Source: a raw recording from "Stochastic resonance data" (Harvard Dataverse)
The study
The authors recorded isolated rabbit sinoatrial node (heart pacemaker) cells in perforated-patch current clamp with calcium imaging. They injected sine-wave or noise currents of different amplitudes to examine what role stochastic resonance (an effect of noise on the response to weak signals) has in these cells.

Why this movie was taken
It is one of forty such recordings, not chosen for what it shows, and may be uneventful. No current is injected for 0-10 s (frames 1-200, the movie's own baseline), 50 pA white-noise current is injected through the pipette for 10-20 s (frames 201-400), and none for 20-30 s (frames 401-600). No drug is listed. Left: calcium indicator fluorescence (dye not recorded), grey. Right: the same field as smoothed dF/F, black 0 to white 0.37, relative to each pixel's slowly varying 25th percentile; movement or focus shifts also show here. There are 600 frames at 50 ms, each averaging 5 camera frames (rate inferred), binned 3x3. Pixel size is unknown, voltage is not shown, and the stack may have been filtered in time. Other cells or debris may be in view, and no label marks the patched cell. Straight horizontal steps or fine grids are probably camera artefacts.

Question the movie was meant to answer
Does the cell's calcium signal differ before, during and after the noise current, and if so, where and how?

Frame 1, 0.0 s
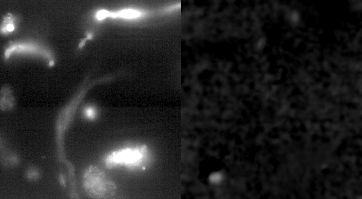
The likeliest working pacemaker cell here is the long, slender, dimly loaded cell that curves through the field and tapers at its ends, the spindle shape typical of sinoatrial node cells, though no label shows which cell is patched. In such cells, other work shows that the sarcoplasmic reticulum leaks small local Ca2+ releases through ryanodine receptors during diastole. These drive inward current through the Na+/Ca2+ exchanger which, with the funny current and Ca2+ channels, carries the membrane to threshold. The action potential then opens L-type channels and triggers a cell-wide Ca2+ transient, which SERCA and the exchanger clear. Some isolated cells beat poorly or not at all, and the experiment asks whether noisy current can push a weak or silent clock across threshold.

At this first baseline moment, with no current injected, the slender cell is at low Ca2+ signal: its dF/F is indistinguishable from background, with neither a transient nor a clear local release. One frame cannot separate dormancy from the pause between beats. The very bright, compact or rounded bodies are probably damaged, Ca2+-overloaded cells or debris. The one strong dF/F spot, on a small round body near the slender cell's lower end, sits beside a dark patch, which suggests drift rather than Ca2+ release.

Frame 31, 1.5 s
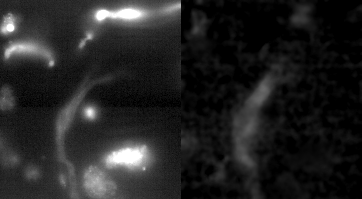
The slender cell is not dormant: with no current injected, it produces a Ca2+ transient of its own. A faint rise at 1.4 s, between the upper body and the widest part, becomes by 1.5 s a signal of about 0.1 along nearly the whole visible body, from the upper taper to the lower end. A spread over that length within about 0.1 s, with no travelling front resolved, fits an action potential opening L-type channels and triggering ryanodine receptors throughout the cell. A fast Ca2+ wave cannot be excluded without voltage. The somewhat brighter upper body may reflect earlier release there, thickness or focus.

From about 0.2 to 1.1 s the same cell carries a weak, flickering rise of only 0.02-0.04, while the field beside it is slightly raised too. It never grows into a cell-wide transient, so it is better read as scattered small releases or an unsettled baseline than as an earlier beat. One transient gives no rate. The low signal at 0.0 s was therefore a pause in an active cell. The small round body's spot fades steadily, without recurring, supporting drift.

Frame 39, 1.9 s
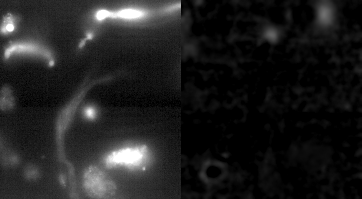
The pacemaker cell completes one full Ca2+ cycle without injected current. The signal at 1.5 s was only its upstroke: by 1.6-1.7 s dF/F climbs along the whole body and into the upper taper, reaching the 0.37 display limit in the body, and during the fall it stays brightest in the narrow lower part. Both ends rise together with no resolved front, strengthening the case for a Ca2+ transient triggered by an action potential. Recovery is also cell-wide, with the signal mostly gone by 1.8 s and at background by 1.9 s, probably because SERCA refills the store while Na+/Ca2+ exchange extrudes the rest. The lower body and a small mid-body spot fade last, suggesting slower local clearance, although movement could also cause this.

During the peak, a small body lying against the lower end shifts along the cell's axis beside a dark patch, while a round body next to the upper cell stays nearly still, so the cell is probably tugging it as it shortens. The separate round body whose spot faded earlier now shows a ring that outlasts the transient, so that signal more likely reflects focus or drift.

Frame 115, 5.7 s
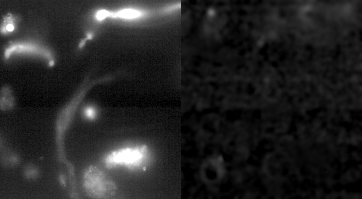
The pacemaker cell stops firing after its beat but does not go silent: from 1.9 to 5.7 s it makes no further cell-wide transient, only local Ca2+ releases. For the first second or so dF/F stays at background along the body and taper, as expected while SERCA refills the store and the Na+/Ca2+ exchanger removes the rest. At 3.6-3.7 s, about 2 s after the beat, a clear release of about 0.1 appears at the widest part and shifts a short way down the body, leaving most of the taper and lower end little changed. A weaker one follows at the widest part near 4.65 s. Each lasts only 0.1-0.2 s.

These are probably ryanodine receptor clusters opening as the store recovers. Such releases can feed exchanger current toward threshold, but here none is followed by a beat, so this current alone was not enough. The pause is thus a real failure to fire, already longer than the transient's duration many times over.

A faint spot on the upper body at 5.1 s barely exceeds the flicker. The ring around the round body comes and goes with no matching transient in the pacemaker cell, supporting focus drift.

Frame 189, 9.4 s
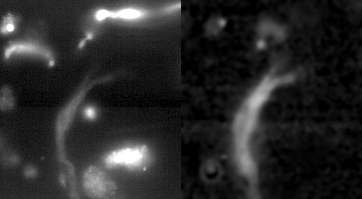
The pacemaker cell keeps releasing Ca2+ locally without injected current, and only after a long failure to fire does it begin another beat. At 7.4-7.6 s a strong release, close to 0.2, starts in the upper body and creeps toward the taper over about 0.2 s while the lower body stays mostly quiet. Smaller releases follow just below the widest part at 7.9 s, near the widest part at 8.3 s, and in the lower body at 8.8 s. By 9.4 s dF/F is raised along nearly the whole cell, to roughly 0.15-0.25.

The moving upper signal is probably a short Ca2+ wave, each ryanodine receptor cluster setting off the next before the wave dies out. The others look like separate sites opening in turn. No full transient precedes any of them, so they are not the remnants of beats. Release becomes frequent in the last two seconds before the cell-wide rise, as expected if it helps exchanger current toward threshold. Yet the cell is quiet at about 9.0-9.2 s, so the 8.8 s release does not run straight into the upstroke.

No full beat has occurred since 1.6 s. Partial and global release before 10 s therefore cannot, by themselves, be credited to noise later.

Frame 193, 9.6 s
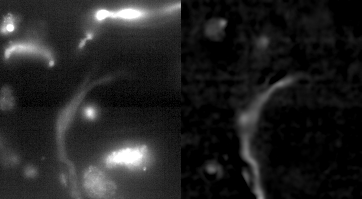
The pacemaker cell fires another spontaneous beat just before the noise begins. The signal at 9.4 s was its upstroke: by 9.5 s, dF/F exceeds the display limit along most of the body and reaches into the taper. Both ends brighten together without a resolved front, so an action potential triggering ryanodine receptors cell-wide explains this better than a wave spreading from the earlier lower patch.

Ca2+ then falls along the whole cell to roughly 0.1 by 9.6 s, presumably through SERCA and Na+/Ca2+ exchange. A spot at the widest part of the body lingers, as in the 1.6 s beat. It may mark the nucleus, where Ca2+ clears late in other heart cells (PMC6373492), but no label confirms this.

Dark patches beside the lower body and taper suggest the cell shortens with the beat, so the narrow late signal is partly movement. The indicator's own fluorescence peaks about 40% above its resting level in both this beat and the first, so a pause of nearly 8 s has not enlarged the transient. The cell could evidently fire fully; what it lacked was a reliable way to reach threshold.

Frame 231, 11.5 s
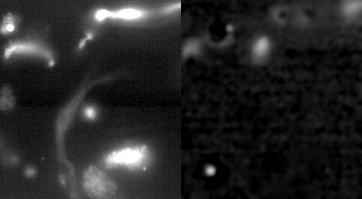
The pacemaker cell finishes its last baseline beat and has not fired a full one in the first 1.5 s of noise. Its Ca2+ is back at background along the whole body by 9.9 s, so SERCA and the exchanger have probably cleared it before the current starts at 10 s. At 10.6 s the cell brightens faintly from the base of the taper to the lower end, to only about 0.05, and is near background again by 10.7-10.9 s.

That even, weak rise could be a small depolarisation letting in some Ca2+ without a full release, but neighbouring bodies brighten at the same moment, so a slight focus shift is equally possible. An even weaker rise at 11.2 s is no stronger evidence.

Noise has therefore produced no obvious immediate increase in firing. The cell's membrane capacitance would filter out much of the fast current, but without voltage this is a guess. The strong spots at 11.5 s lie on other bodies; several change together, some with dark centres, favouring movement or focus over Ca2+ release.

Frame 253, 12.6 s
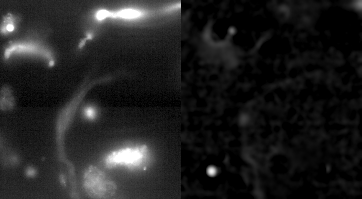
The pacemaker cell fires its first clear full beat under the noise current, so the noise has not silenced it. The cell is at background at 12.3 s, exceeds the dF/F display limit from taper to lower body at 12.4 s, and is almost clear by 12.6 s. This again fits an action potential triggering ryanodine receptors cell-wide, then rapid removal by SERCA and Na+/Ca2+ exchange. The spot at the widest part lingers as in baseline beats, and a dark patch beside the lower end again suggests shortening.

At 11.7 s the cell showed a weaker rise, mainly in the upper body and gone by 11.9 s. Neighbouring spots faded as it appeared, so local Ca2+ release is likelier than a shared focus shift, though its blunt lower edge could be partly artefact. Ca2+ was back at background before the beat, so the release did not build directly into it. Similar partial and full events occurred at baseline, so noise cannot yet be credited.

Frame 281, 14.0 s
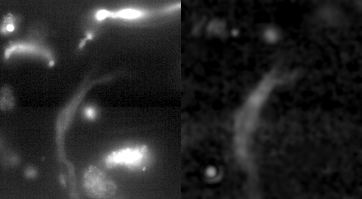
The pacemaker cell rests for over a second under the noise, then releases Ca2+ along its whole body again. Its dF/F is at background from 12.9 to 13.8 s, with no full transient, so the noise is not driving rapid firing. By 14.0 s the signal is raised from the taper to the lower body, to roughly 0.1-0.15.

This is probably the upstroke of a beat about 1.7 s after the last: it fills the cell's width, as at 1.5 s, without the lingering mid-body spot of recovery. A weaker release that never becomes a full beat is still possible. No local release is resolved at 13.8 s, so any trigger was small, brief or electrical. The slightly brighter upper body could reflect earlier release there, thickness or focus. Spots on other bodies also change at 14.0 s, but a focus shift alone would not readily produce such an even rise confined to this cell.

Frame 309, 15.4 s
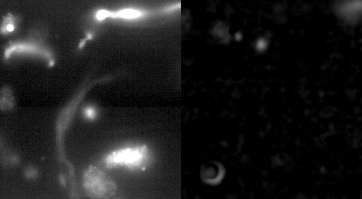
The pacemaker cell completes its second full beat under the noise, then returns to diastole. The signal at 14.0 s was its upstroke: dF/F passes the display limit along most of the body by 14.1 s, about 1.7 s after the last peak, and reaches into the taper and lower end. By 14.3 s only a faint, narrow trace remains, with a spot lingering at the widest part of the body, the recovery pattern left by the earlier full beats. By 14.5 s the whole cell is at background, so SERCA and the Na+/Ca2+ exchanger have cleared the Ca2+ about as quickly as at baseline.

The late spot's return at the same site favours a fixed feature, such as the nucleus or a slowly clearing region, though shortening with each beat could also reproduce it.

From 14.5 to 15.4 s the cell shows no clear local release or new beat. Noise is therefore not producing rapid firing, yet two full beats within 2 s is already closer spacing than the single 7.9 s interval before the current. The round body's ring persists through this rest, supporting focus or drift.

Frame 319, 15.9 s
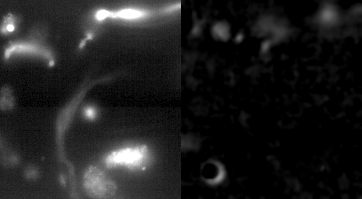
The pacemaker cell fires a third full beat under the noise, seen from start to finish. Its Ca2+ is at background at 15.4 s, rises faintly in the upper body at 15.5 s, then fills the cell within one or two frames and peaks at 15.6 s. The early patch may be late-diastolic ryanodine receptor release helping the exchanger toward threshold. It could equally be the uneven or time-filtered start of the upstroke, although weaker releases also favoured this region at 11.2 and 11.7 s. An action potential best explains the near-simultaneous spread.

Ca2+ clears by 15.9 s. The spot at the widest part is again last to fade, and dark patches by the lower end suggest shortening.

Beats near 12.4, 14.1 and 15.6 s are 1.5-1.7 s apart, whereas before the current the same cell went 7.9 s between full beats, with only local releases in between. The cell is therefore firing more often than at baseline. That fits noise carrying a hesitant membrane to threshold, but a slow spontaneous recovery of its own clock would look the same in one trial.

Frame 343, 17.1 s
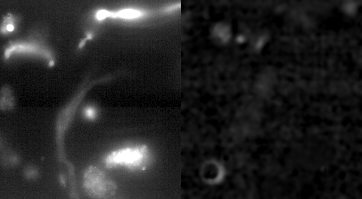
The pacemaker cell spends another full second in diastole, then may be starting its next Ca2+ release. From 16.1 to 16.9 s its body and taper show no clear dF/F above background, so the noise has not triggered an extra beat.

At 17.1 s a faint, diffuse rise appears along the upper body and toward its widest part, about 1.5 s after the last upstroke. Both the timing and the place match the weak upper-body signal just before the 15.6 s peak, so ryanodine receptors there are probably beginning to release Ca2+, either late in diastole or as the upstroke starts. The rise is barely above a slight brightening across the whole field, so only a following cell-wide transient would confirm it. If one follows, it would extend the run of intervals near 1.6 s under the noise, a rhythm this cell did not show before the current.

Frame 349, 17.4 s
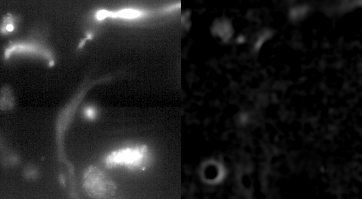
The pacemaker cell fires its fourth full beat under the noise, confirming that the faint upper-body rise at 17.1 s led into a cell-wide release. One frame later, at 17.2 s, dF/F is raised from taper to lower body, and it then reaches the display limit along part of the body. Because only about 50 ms separates the two, the faint rise was more probably the foot of the upstroke, perhaps smeared by time filtering, than a separate late-diastolic release.

Ca2+ falls throughout the cell from 17.3 s and is nearly at background by 17.4 s, leaving only the familiar spot at the widest part. Dark patches beside the lower body and taper again suggest shortening.

Beats near 12.4, 14.1, 15.6 and 17.2 s give intervals of about 1.7, 1.5 and 1.6 s. Such regularity means the noise does not simply fire the cell at random moments; each beat probably has to wait for the cell's own recovery before noise or local release can tip it over. The pace is slow beside the roughly three beats per second recorded from isolated rabbit node cells (PMC3621208), yet far quicker than this cell's own 7.9 s interval before the current.

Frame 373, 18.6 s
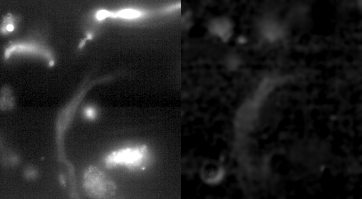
The pacemaker cell rests after its fourth beat, makes a weak release that dies away, and then begins a second, separate rise. Its dF/F is at background from 17.6 to 18.2 s. At 18.3-18.4 s a faint signal of about 0.05 appears from the upper body to the widest part, about 1.1 s after the last peak, but it has fallen back by 18.5-18.55 s. At 18.6 s a new rise fills the cell from the taper toward the lower end.

The first signal is probably a small ryanodine receptor release that brought too little exchanger current to reach threshold, or a weak depolarisation by the noise that failed to fire the cell. Because a return to near background separates it from the 18.6 s rise, it cannot simply be the foot of that rise, though it may have helped bring the membrane closer.

The 18.6 s signal fills the cell's width without the late mid-body spot, so it is more probably an upstroke than recovery. It comes about 1.5 s after the last upstroke, in line with the earlier intervals. A full beat is not yet shown.

A diffuse flash near the arched body at 17.8 s has no counterpart in this cell and could be drifting or out-of-focus material.

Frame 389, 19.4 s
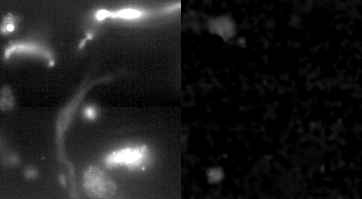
The pacemaker cell fires its fifth full beat under the noise, so the rise at 18.6 s was its upstroke. By 18.7 s dF/F is at or near the display limit from the upper body to the lower body and is high in the taper, which an action potential recruiting ryanodine receptors throughout the cell explains best. From the first cell-wide rise to the peak takes only about 0.1 s. The weaker release at 18.3-18.4 s had already subsided, so any help it gave was through charge left on the membrane or Ca2+ too low to see, not a release that grew into the beat.

Recovery is fast: only a weak trace and the familiar spot at the widest part remain at 18.9 s, and the whole cell is at background from 19.0 to 19.4 s, with no local release.

This peak follows the last by about 1.5 s, keeping the run at 1.5-1.7 s. A return to long pauses after the noise stops at 20 s would favour an effect of the current; an unchanged interval would favour a clock that had sped up by itself.

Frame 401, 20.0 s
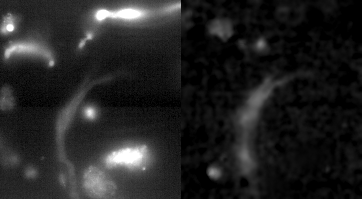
The pacemaker cell fires its sixth full beat under the noise, just before the current ends, and fires it early. Ca2+ is at background at 19.75 s, rises faintly from the upper body to the widest part at 19.8 s, and is high from taper to lower body by 19.9 s. By 20.0 s it has fallen cell-wide to roughly 0.1, unevenly, with a dark patch at the lower end again suggesting shortening. The faint lead, one or two frames long, could be late-diastolic ryanodine receptor release or the foot of the upstroke.

This peak follows the last by only about 1.2 s, the shortest interval so far. The noise may have pushed the membrane to threshold sooner, though release timing also varies by itself from beat to beat in isolated node cells (PMC3695077). The transient is also the smallest so far, with fluorescence rising about 29% against 34-45% in the earlier beats. A store or release machinery that had less time to recover would explain a small beat after a short rest. Because this beat began under noise, its decay after 20 s cannot count as recovery behaviour; the next intervals can.

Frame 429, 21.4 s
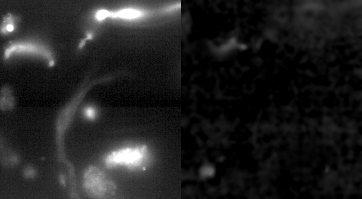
The pacemaker cell clears its last noise-driven-or-spontaneous beat and stays in diastole through the first 1.4 s without injected current. Its Ca2+ is already at background along the whole body and taper at 20.1-20.3 s, so removal, presumably by SERCA and the Na+/Ca2+ exchanger, remains fast. No new transient and no clear local release appears up to 21.4 s.

The pause has now reached about 1.5 s since the 19.9 s peak, longer than the preceding 1.2 s interval and close to the 1.5-1.7 s intervals under noise. It therefore shows neither a lasting acceleration nor silencing; the time of the next beat will tell more.

The arched body's edge brightens gradually from 21.0 s while the quiet pacemaker cell shows nothing. Its earlier bright-and-dark pairing suggests slow drift rather than a coordinated Ca2+ response to the current ending.

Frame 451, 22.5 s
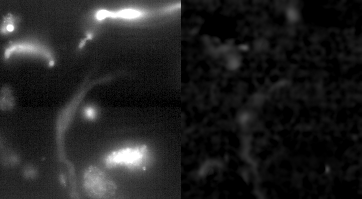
The pacemaker cell fires its first full beat since the noise stopped, so it still beats without injected current, but only after a longer pause. Ca2+ stays at background through 22.0 s. A faint rise from the upper body to the widest part at 22.15-22.2 s is followed by a cell-wide transient at the display limit by 22.3 s. The faint signal could again be late-diastolic ryanodine receptor release or the foot of the upstroke. By 22.5 s only a weak trace and the usual spot at the widest part remain, so the beat's extent and removal look unchanged. Its fluorescence rises about 37%, more than the early 19.9 s beat, as expected after a longer rest.

This peak comes about 2.4 s after the last, against 1.2-1.7 s between full beats under noise. That weakens the case for one unaltered clock and fits noise helping the membrane reach threshold, as does the 7.9 s interval before the current. However, it is one interval, and the roughly 2.9 s gap from 9.5 to 12.4 s lay mostly under noise. The next intervals matter most.

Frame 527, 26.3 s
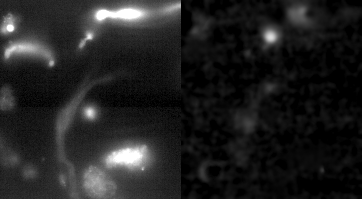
The pacemaker cell falls back into a long pause filled only with local Ca2+ releases: no full beat follows the one at 22.3 s up to 26.3 s. The cell stays near background at first. At 24.75-24.9 s a clear patch of about 0.1 lights the upper body, with a smaller spot lower down, and a weaker one appears from the upper body to the widest part near 25.8 s. By 26.3 s signal rises again in two places, at the narrowing into the taper and around the widest part, leaving the lower end nearly unchanged.

These are probably ryanodine receptor clusters opening once the store has had more than 2 s to refill, the same delay after which the first clear release followed the 1.6 s beat. Each fades within about 0.2 s without recruiting the cell, so the exchanger current it brings is not enough to reach threshold. This 4 s wait is longer than any interval between full beats under the noise and resembles the 7.9 s baseline pause, so the quicker firing has not persisted without current.

The strong spot on the small separate body could be movement, focus or its own Ca2+ rise; it says nothing about the pacemaker cell.

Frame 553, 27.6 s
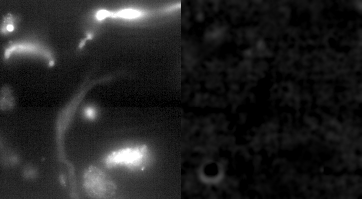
The pacemaker cell makes two partial Ca2+ releases without injected current, and neither becomes a clear full beat. From 26.35 to 26.6 s one signal moves out from the upper body into the taper while a second, below the widest part, shifts briefly downward and fades. Two fronts moving apart suggest that release began between them and spread both ways as a short wave. By 26.8 s it is nearly gone.

After a quiet moment at 27.0-27.15 s, a faint mid-body rise at 27.2 s grows by 27.35-27.4 s into a strong release in the upper body and widest part, with a weaker patch in the lower body. The taper stays almost dark and the lowest part rises little. Fluorescence averaged over the cell rises only about 15%, against 29-45% in the full beats, and fewer than half of the cell's area is clearly raised. It also builds over about 0.2 s, more slowly than a full beat. This is better explained by several ryanodine receptor sites firing together than by an action potential, though without voltage a small or failed one is possible. A dark patch beside the lower end suggests that even this release shortens the cell. Clearance remains fast, with background reached by 27.6 s.

The last full beat therefore remains the one at 22.3 s.

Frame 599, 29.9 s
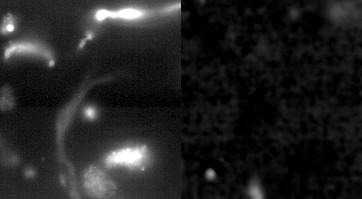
The pacemaker cell ends the recording with a travelling Ca2+ wave and no further full beat. At 28.4 and 28.8 s, faint patches in the upper and lower body suggest small ryanodine receptor releases, though they barely exceed the flicker. At 29.25-29.3 s a release appears at the widest part. It then moves steadily down the lower body and reaches the lower end by 29.85-29.95 s, while the sites it has passed go quiet behind it. It covers about 60% of the visible cell length in some 0.65 s, whereas a full beat lights the whole cell within a frame or two. Such continuous movement shows a Ca2+ wave, each release triggering the next, rather than two independent sites. The separate round body turns from a ring into a sharper spot, supporting focus drift, which would not explain signal travelling along the cell.

Full beats came at 1.6 and 9.5 s before noise, six times during it, and once, at 22.3 s, afterward. Clear partial releases came mostly without current, about 2 s or more after a beat or large release. Frequent beats may therefore empty the store before such releases can build. The noise probably favoured full beats, but one trial, uneven spontaneous firing and missing voltage leave cause unproven.

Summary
A sinoatrial node cell beats when its membrane reaches threshold. In other studies, funny current, Ca2+ channels and exchanger current driven by diastolic ryanodine receptor release bring it there (PMC3695077). The action potential then triggers Ca2+ release throughout the cell, and SERCA and the Na+/Ca2+ exchanger remove it.

This slender cell, presumed to be the patched one, fired two full Ca2+ transients without current, at 1.6 and 9.5 s. The 7.9 s between them held only local releases, clearest at 3.65, 7.5, 7.9 and 8.8 s. Under noise it made a partial release at 11.7 s, then full beats at 12.4, 14.1, 15.6, 17.2, 18.7 and 19.9 s. Afterward it fired one full beat, at 22.3 s. The rest was local: 24.8 s, a short spreading release at 26.35-26.6 s, a large but partial release at 27.4 s that spared the taper, and a wave travelling from the widest part to the lower end at 29.25-29.95 s. Full beats rose almost simultaneously from taper to lower end, which fits action potentials, though voltage is not shown. Each cleared within a few tenths of a second, and the cell apparently shortened.

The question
Yes, in how often the cell fires fully: two full beats in 10 s before, six during, one after. From 12.4 s the noise period contained a run with peaks 1.2-1.7 s apart; the intervals outside it were 7.9 s before and at least 7.7 s without a full beat at the end. The change is not a switch, because the first beat came 2.4 s after noise onset and one beat followed 2.4 s after the last under noise. Local releases differ in the opposite way: about five clear events before (after the first beat), one during, six after. Full transients covered the same cell length throughout. Their peaks in indicator fluorescence, 29-45% above rest, followed the preceding rest more than the current: the smallest (19.9 s) came after the shortest interval.

This suggests that the cell was close to threshold but fired unreliably, and that noise helped it across, as stochastic resonance would predict. Five other recordings fit: under noise, two quiet cells fired (none to one large transient in 575, none to two in 612) and a slow one sped up (604), while two fast ones did not (610, 637). One trial, uneven spontaneous firing and missing voltage leave cause unproven.

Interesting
1. The upper body brightens first. A faint rise there precedes full beats at 15.5, 17.1, 19.8 and 22.2 s, and in all nine beats it leads the lower body, by about 0.01 s on average. Ryanodine receptor release there may help start beats, or this may be the upstroke's foot; a similar rise at 18.3-18.4 s faded before the next beat began. Moderate confidence in the pattern, low in cause. Test with faster, unfiltered imaging and simultaneous voltage, then low-dose ryanodine.

2. Local releases follow long rests. The clear ones come about 2 s or more after the last full beat or large release, so beats every 1.6 s may empty the store before they can build. The alternative is that noise suppresses them directly. Moderate confidence in the timing, low in mechanism. Test by pacing the same cell at 1.6 s without noise and measuring store content with caffeine.

3. A spot at the widest part often fades last (9.6, 14.3, 17.4 s), although at 20.0 s decay is uneven elsewhere too. It could mark slow nuclear clearance, known from ventricular cells (PMC6373492), or movement. Low confidence; test with a nuclear dye and a contraction blocker.

